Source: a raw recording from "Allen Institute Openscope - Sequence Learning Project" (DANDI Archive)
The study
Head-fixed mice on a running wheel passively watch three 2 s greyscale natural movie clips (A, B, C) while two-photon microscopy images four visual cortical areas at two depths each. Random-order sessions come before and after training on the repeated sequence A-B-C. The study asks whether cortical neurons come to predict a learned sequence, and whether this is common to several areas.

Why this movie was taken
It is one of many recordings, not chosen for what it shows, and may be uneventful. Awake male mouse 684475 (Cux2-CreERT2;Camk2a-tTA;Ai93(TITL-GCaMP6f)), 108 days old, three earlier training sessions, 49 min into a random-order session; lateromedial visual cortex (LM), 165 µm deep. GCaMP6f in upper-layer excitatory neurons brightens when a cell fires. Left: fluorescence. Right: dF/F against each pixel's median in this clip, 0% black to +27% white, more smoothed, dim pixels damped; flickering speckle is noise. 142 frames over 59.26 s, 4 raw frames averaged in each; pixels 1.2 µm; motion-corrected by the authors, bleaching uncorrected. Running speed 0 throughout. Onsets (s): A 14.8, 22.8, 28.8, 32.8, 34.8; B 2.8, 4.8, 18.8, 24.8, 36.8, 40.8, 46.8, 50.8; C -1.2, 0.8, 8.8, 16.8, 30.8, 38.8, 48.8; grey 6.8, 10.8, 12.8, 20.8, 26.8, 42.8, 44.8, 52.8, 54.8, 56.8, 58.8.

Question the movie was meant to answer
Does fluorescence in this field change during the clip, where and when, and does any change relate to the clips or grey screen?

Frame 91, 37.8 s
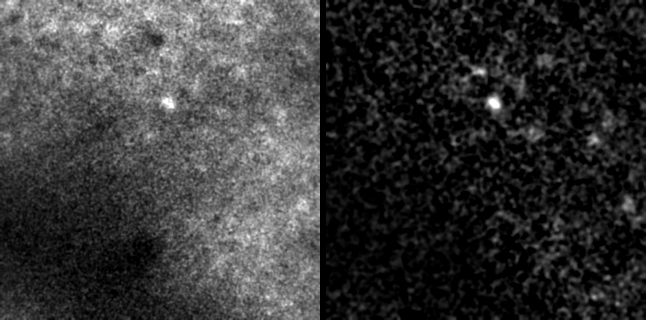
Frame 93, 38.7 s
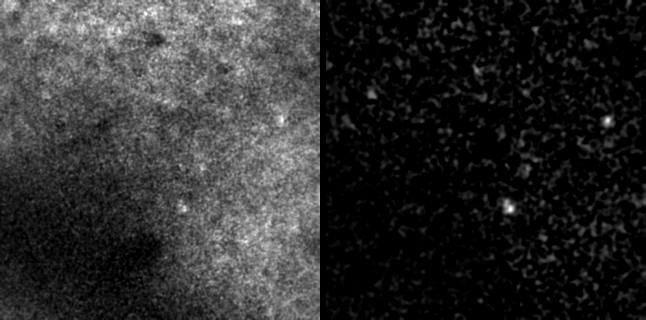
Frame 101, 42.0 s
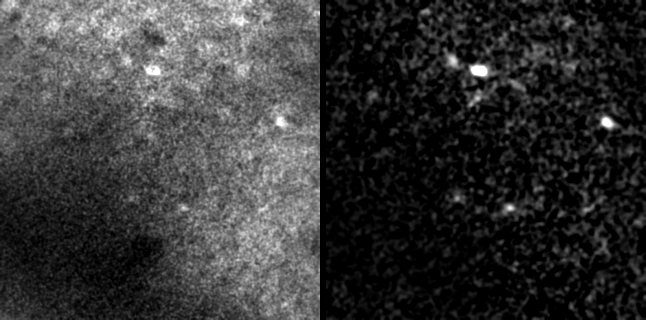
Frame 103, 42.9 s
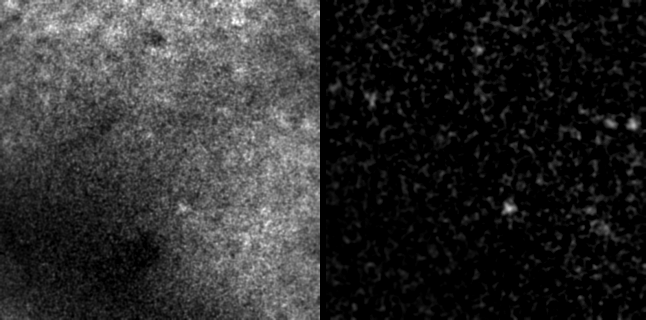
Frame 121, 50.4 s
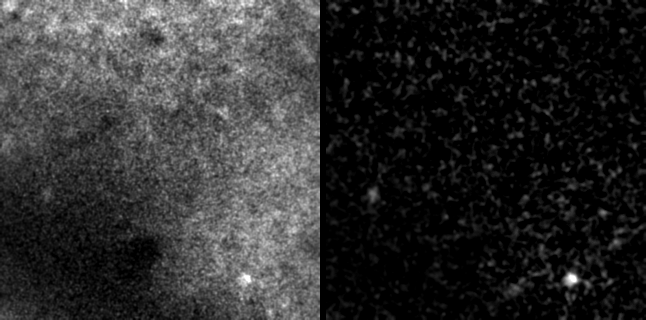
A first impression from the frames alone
A late-C neuron fires only in the two Cs that follow B, the trained transition. Seen: the same site is weakly active at 40.3 s, peaks at 40.8 s and exceeds the scale at 50.4 s, about 1.5-2.0 s into the Cs at 38.8 and 48.8 s. From the onset list, these are the only Cs in the clip known to follow B. No such source was noted, or is visible in the sampled sheets, during Cs preceded by C (0.8 s), grey (8.8 s) or A (16.8, 30.8 s). The dim-region cell, in contrast, rises in every C. Background: this mouse had three earlier training sessions with A-B-C. Inference: the cell may be gated by the preceding clip, as sequence memory would predict. Strong confound: both B-to-C cases are also the last two Cs, so slow drift in focus or responsiveness fits equally. Only two positive cases.

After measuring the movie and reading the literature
Late-C firing after B: sequence memory undecided
One visual-cortex neuron lit up late in both presentations of clip C that followed clip B in this minute (2 of 2, against 0 of 4 others), but it was silent at the one such test the next day (0 of 1), so unreliable firing remains likelier than memory of the trained sequence, and the clip is too short to decide.

What cannot be settled comes first. The decisive test, this cell's response to every C in the roughly 70-minute session sorted by predecessor, with pupil and time as covariates, cannot be run on these excerpts. The one post-training test available elsewhere came out against gating, though weakly.

Seen: one soma-sized source in lateromedial visual cortex stays at baseline except for two transients, 25% and 24% above baseline, rising 1.5-1.6 s into the Cs at 38.8 and 48.8 s. These are the two Cs preceded by B. The four other complete Cs give nothing. So the first reader's observation is right: 2 of 2 against 0 of 4. The comparison cell rises in 7 of 7 Cs. Focus drift is not supported.

Untested: the cause. The excerpt places both B-to-C cases last, so time and predecessor cannot be separated. I registered two other recordings of the field to this one. The next day the cell was silent in a full A-B-C, 0 of 1, while its largest, marginal deflection (z 4.1) was late in a C that followed C. The reliable comparison cell also failed on that B-to-C trial, so the failure counts for little. Before training the cell was silent in 11 of 11 Cs, which says nothing specific about a gate.

I first argued that predecessor sorting is cheap by chance. Shuffling contradicts this: 6 of 18 repeat-responding sites are perfectly sorted against 2.8 expected (P 0.032), and 3 follow a single predecessor against 0.42 (P 0.0045, criterion chosen afterwards). Checked in the other movies, the A-to-B example loses its exclusivity; the A-to-C example keeps a partial preference, including before training. Some dependence on stimulus history probably exists in this field, without need of learning. The increase in activity at 30-50 s that I took for a state change is not significant (P 0.14).

My reading, an inference at about 65%, is a late-C cell that responds on few presentations. Sparse, precisely timed movie responses with variable gain are established in mouse V1 (PMC8397750). Unlearned history gets about 14% and learned gating about 10%. Context-selective cells after sequence training were examined in V1 with gratings (PMC10849505); gating by a natural clip in LM would be new, but one cell with two events does not show it. No source paper was found.

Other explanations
1. Learned gating of C by B. For: 2 of 2 against 0 of 4; mouse trained on A-B-C; pre-training 0 of 2. Against: next day 0 of 1; order confound; one positive was grey-B-C. Pre-training silence is not specific: 0 of 11 Cs of any kind. About 10%.

2. Unlearned stimulus history (adaptation or carry-over). For: excess predecessor sorting in this field. The C-onset cell at (238,13) answers C after A (z 6.0, 7.6) and not after B or C (1.5 or less) in the main movie; next day it answers after A and grey (4.4-5.6) but not B or C; pre-training it is weaker but again greatest after A. Against: that cell acts at 0.2-0.9 s, this one at 1.5 s; next-day B-to-C silent. About 14%.

3. State change (arousal, gaze, pupil). Included in the best explanation. Running was zero; pupil and gaze are not supplied, so untested. Activity increase not significant.

4. Two-back B, as in B-C-C. The largest deflection in each other same-mouse movie falls late in the second C of B-C-C (z 4.1 next day, 3.0 pre-training). Both marginal and noticed afterwards; about 2%.

5. Two spontaneous events at like phase: about 6%.

6. Drift, motion, bleaching or display: flat registration, raw-unit local-background-subtracted signal. About 1%.

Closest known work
Nearest to the favoured reading: PMC8397750 (opened). Mouse V1 layer 2/3 responds to repeated natural movies in sparse, precisely timed episodes whose gain varies; it states that trial-to-trial variability within sessions is high. Same: brief response at a fixed movie moment with unstable strength. Differs: V1 not LM, one repeated movie, emphasis on weeks, no predecessor analysis in the passages read.

Nearest to the sequence reading: PMC10849505 (opened). Multi-day ABCD training in mouse V1 layer 2/3; cells classified by stimulus with and without sequence context, e.g. C in ACBD but not ABCD. Differs: 250 ms gratings, fixed blocks of repeats, V1. It found no elevated response to substitution but did to omission.

Left as new, if true: single-cell gating by the preceding natural clip in LM. It is not established here.

PMC12829946 and PMC12696618: seen in search only, not opened.

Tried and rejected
- Focus or lateral drift: flat shifts and correlations.
- Response belongs to the following B: rises precede B both times, and C-to-B at 2.8 and 18.8 s gives nothing.
- Cell out of plane elsewhere: local registration correlation 0.91 next day and 0.78 pre-training. Plane match is good next day, less certain pre-training, so pre-training silence may partly be depth (175 against 165 um).
- My own claim that predecessor sorting is no commoner than chance: refuted by shuffling.
- My own statement that two late-B cells ignored the last B: wrong; they reach z 4.6 there, just below threshold.
- A neighbour that seemed to answer only A-to-B at (68,121): not exclusive. It answers grey-to-B in both other movies and C-to-B at z 5.1 in a slightly different measurement of the main one.
- A population preferring B-to-C: only this cell answers both B-to-C Cs exclusively in the main movie (1 of 71 sites); pre-training four sites hit one B-to-C alone and none hit both; next day none.

